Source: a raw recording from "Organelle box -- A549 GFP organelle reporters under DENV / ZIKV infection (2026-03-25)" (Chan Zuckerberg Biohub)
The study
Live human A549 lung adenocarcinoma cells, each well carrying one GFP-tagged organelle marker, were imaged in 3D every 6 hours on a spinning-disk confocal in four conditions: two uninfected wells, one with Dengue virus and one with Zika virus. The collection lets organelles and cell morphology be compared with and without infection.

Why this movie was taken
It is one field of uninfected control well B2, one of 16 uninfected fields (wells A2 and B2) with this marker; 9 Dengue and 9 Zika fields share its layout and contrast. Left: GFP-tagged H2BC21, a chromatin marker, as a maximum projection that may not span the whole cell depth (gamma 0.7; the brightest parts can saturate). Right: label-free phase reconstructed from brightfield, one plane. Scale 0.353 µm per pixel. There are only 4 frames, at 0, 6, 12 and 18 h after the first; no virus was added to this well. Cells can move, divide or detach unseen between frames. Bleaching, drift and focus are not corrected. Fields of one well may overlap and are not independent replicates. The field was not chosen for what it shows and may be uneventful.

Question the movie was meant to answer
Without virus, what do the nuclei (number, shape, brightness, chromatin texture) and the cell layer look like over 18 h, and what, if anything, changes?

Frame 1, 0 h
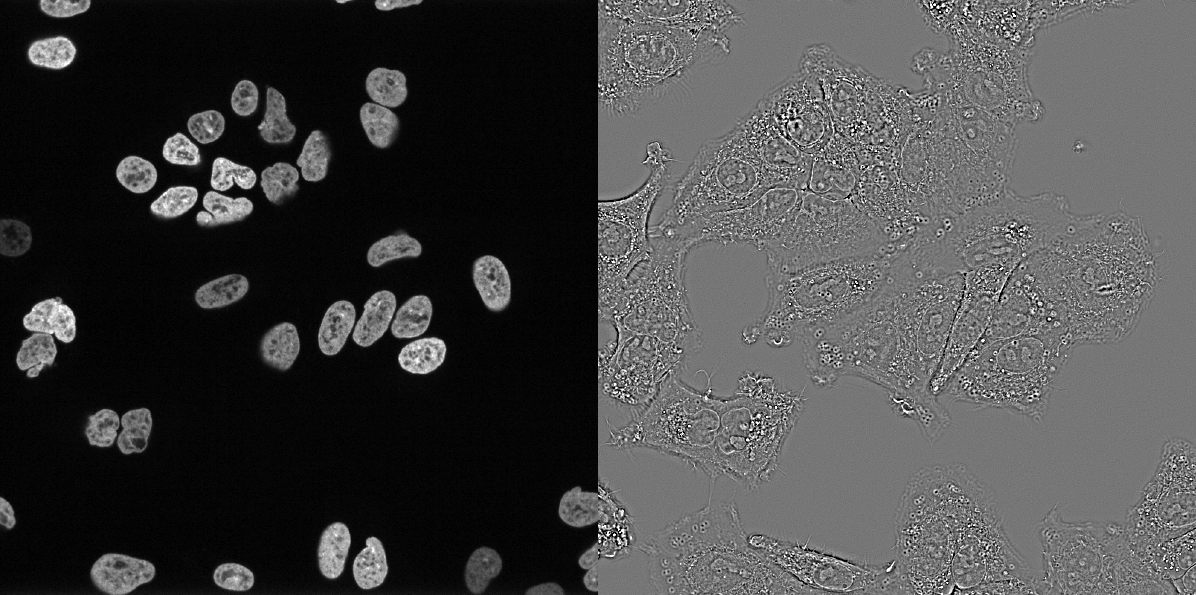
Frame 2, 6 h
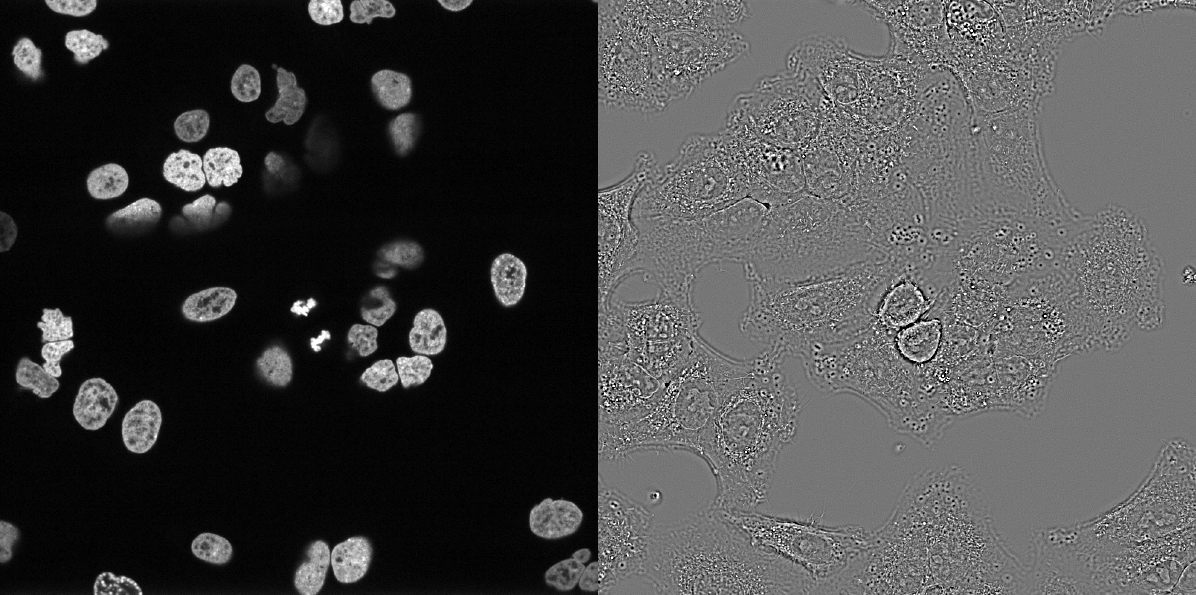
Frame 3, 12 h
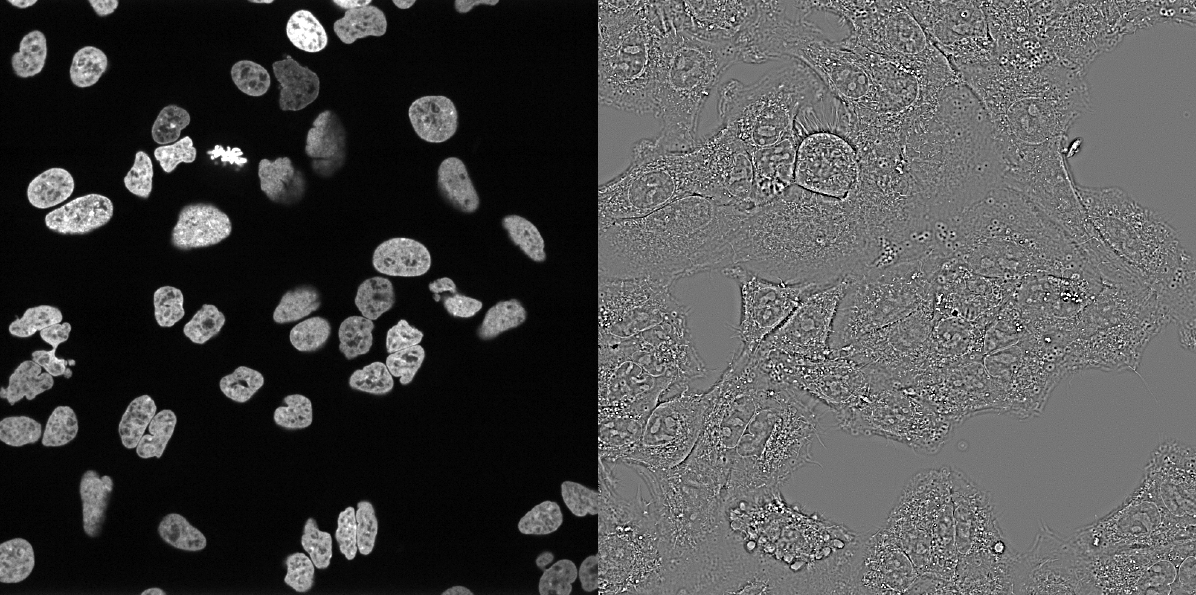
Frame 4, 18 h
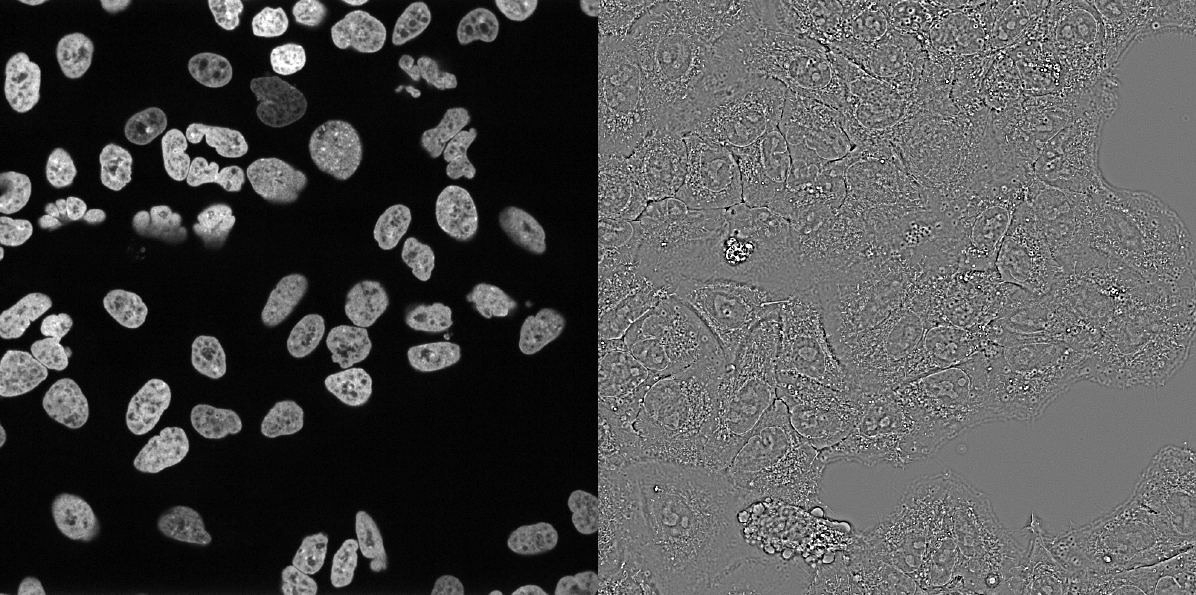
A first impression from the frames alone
Misshapen nuclei accumulate in a few neighbourhoods, apparently as products of divisions during the movie. At 18 h the most lobed nuclei sit mainly in the upper island and beside the right-hand gap: the group at the former chromosome plate, a chain of small lobes, two finger-lobed nuclei and two multi-piece nuclei. Several lie where a single large nucleus or the plate was at 12 h. The 6 h telophase pair and the lower-left divisions instead gave mostly smooth ovals. Lobing was present at 0 h, so it is not wholly new. The clustering suggests that segregation errors run in certain lineages (inherited aneuploidy, high H2BC21-GFP) or that imaging stress affects some mitoses. This matters for the infected fields, where a time-dependent rise in lobed nuclei could be mistaken for a viral effect.

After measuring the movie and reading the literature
Misshapen nuclei often follow division, then many smooth
In uninfected lung cancer cells, nuclei that appear to have just divided are misshapen about three times as often as undivided ones and many misshapen nuclei look smoother six hours later, so their overall share does not grow.

Two parts of the finding failed or lack support. Lobed nuclei do not accumulate: the fraction is 0.14 at 0 h and 0.15 at 18 h in this field, and 0.13 to 0.10 in four pooled control fields, although one of them, A2_2, rises late. A lineage effect is unsupported: among 11 candidate sister pairs, three had both daughters lobed against 2.3 expected by chance. Eleven pairs cannot exclude it, and no lobed mother survived checking by eye.

What remains is a link with recent division. At 18 h, 8 of 51 nuclei are strongly lobed and lie mainly in the upper island and by the right gap, closer together than chance (p=0.020). Adjacent sisters inflate that figure, and no other control clusters significantly at 18 h. In the upper island, two large smooth nuclei, a metaphase plate and two small nuclei at 12 h become eight small nuclei at 18 h, each with about half the large nuclei's histone signal or less. Three divisions would give that number, but which nucleus came from which is uncertain.

I therefore counted candidate divisions in the four control fields. Of 14 found, 11 survived inspection, and 7 of these gave at least one lobed daughter: 10 of 22 daughters against 20 of 131 undivided nuclei (p=0.0025). Keeping only the eight clearest, it is 6 of 16 (p=0.039). Over six hours, 24 undivided nuclei went from lobed to smooth and 6 the other way; 14 stayed lobed. More than half of the daughters were not lobed. The Dengue field shows no newborn excess (2/8 vs 12/42). The rule is thus a tendency, measured here in two wells of one experiment, with cutoffs chosen after viewing and curation not blind.

Projection could contribute. A partial-depth projection can clip or blur a tilted nucleus, particularly at 6 h; touching nuclei merge into one mask and seem lobed. The clearest 18 h shapes are sharp and lobed to the eye, but the exact excess is less secure. The movie excerpt has six-hour gaps, so parentage is inferred throughout.

Seen: shapes, counts and changes. Untested: mechanism. Bridges and fragments suggest segregation errors in some cells, while envelope reassembly and crowding remain open. Tag brightness has no pooled effect (rho -0.05), though A2_2 shows one (-0.40).

The record reports none of this. The nearest paper opened, PMC13327547, shows lobulation acquired through mitosis under progerin. New here is only a small count in untreated A549 and the frequent return to smooth. For infected fields, recent division is a factor to match before attributing lobing to virus.

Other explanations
1. Lineages prone to lobing, including segregation errors (about 20% for a heritable family effect). FOR: clustering at 18 h; bridge and fragments in the lower left. AGAINST: sister pairs with 0/1/2 lobed were 4/4/3, expected if independent 3.3/5.5/2.3; only 11 events, so weak. Lobed mothers could not be scored: the 3 candidates were rejected by eye. No faulty anaphase was seen giving the upper-island nuclei; aneuploidy not measurable.
2. Artefact of projection, blur or segmentation (about 20% for the size of the newborn excess; under 5% for the clearest 18 h shapes).
3. Crowding, spreading or actin mechanics (about 20%). FOR: lobed nuclei in tight groups. AGAINST: close central nuclei are smooth. Not separable from kinship.
4. High H2BC21-GFP (about 7%). FOR: A2_2 rho -0.40 (p<0.001); the upper family is bright. AGAINST: pooled rho -0.05 (p=0.21), Dengue +0.26, dim lobed right pair.
5. Accumulating light stress (about 5%). AGAINST: lobing at 0 h, no pooled rise. No unimaged control.
6. Immigration of lobed nuclei (about 10% for the upper group; open for the multi-piece nucleus). AGAINST: the upper-island count fits three divisions.

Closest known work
Nearest opened: PMC13327547 (passages): progerin-expressing U2OS nuclei become strongly lobulated only after mitosis and envelope reassembly; under 3% misshapen without induction. Same: lobing appears through division. Differs: induced laminopathy. Left as new: a count in untreated A549, and the drift back to smooth.
PMC7072206 (passages): excess TPX2 gives doughnut-shaped daughter nuclei from telophase. Differs: overexpression, RPE-1.
PMC6039982 (passages): A549 pedigrees with sister correlations; lobulated nuclei under yessotoxin. Differs: toxin; passages read do not measure lobing after control divisions.
PMC10308086 (passages): excess lamina area folds the nucleus and smooths with spreading. Differs: model, spreading rather than cell cycle.
PMC6359495 (passages): missegregation and micronuclei after chromokinesin depletion. PMC5870926 (passages): lobulated nuclei after KPNA7 depletion. Both perturbations.
Not opened: PMC10322708, PMC6505630.

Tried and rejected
Accumulation: rejected for pooled controls, though A2_2 alone rises. Clustering as a general feature: not significant in any other control at 18 h. Family effect: no support in 11 sister pairs. Uncurated division result (14/28 vs 20/131, p=0.0002) replaced by the curated one, because events 4 and 5 are merged neighbours and 9 is doubtful; curation was not blind. Raw size correlation ran opposite in sign to a simple mask-merging bias but is driven by fragments (rho 0.32), recomputed at 0.19. Tag brightness: no pooled effect. Plate signal unusable (saturation; 892 pixels at 12 h). Splitting a lower-left pair failed. Threshold and tests were chosen after seeing the images. Zika field stays low (0-0.05) and Dengue peaks only at 12 h (0.12, 0.11, 0.26, 0.10): one field each, no virus claim.

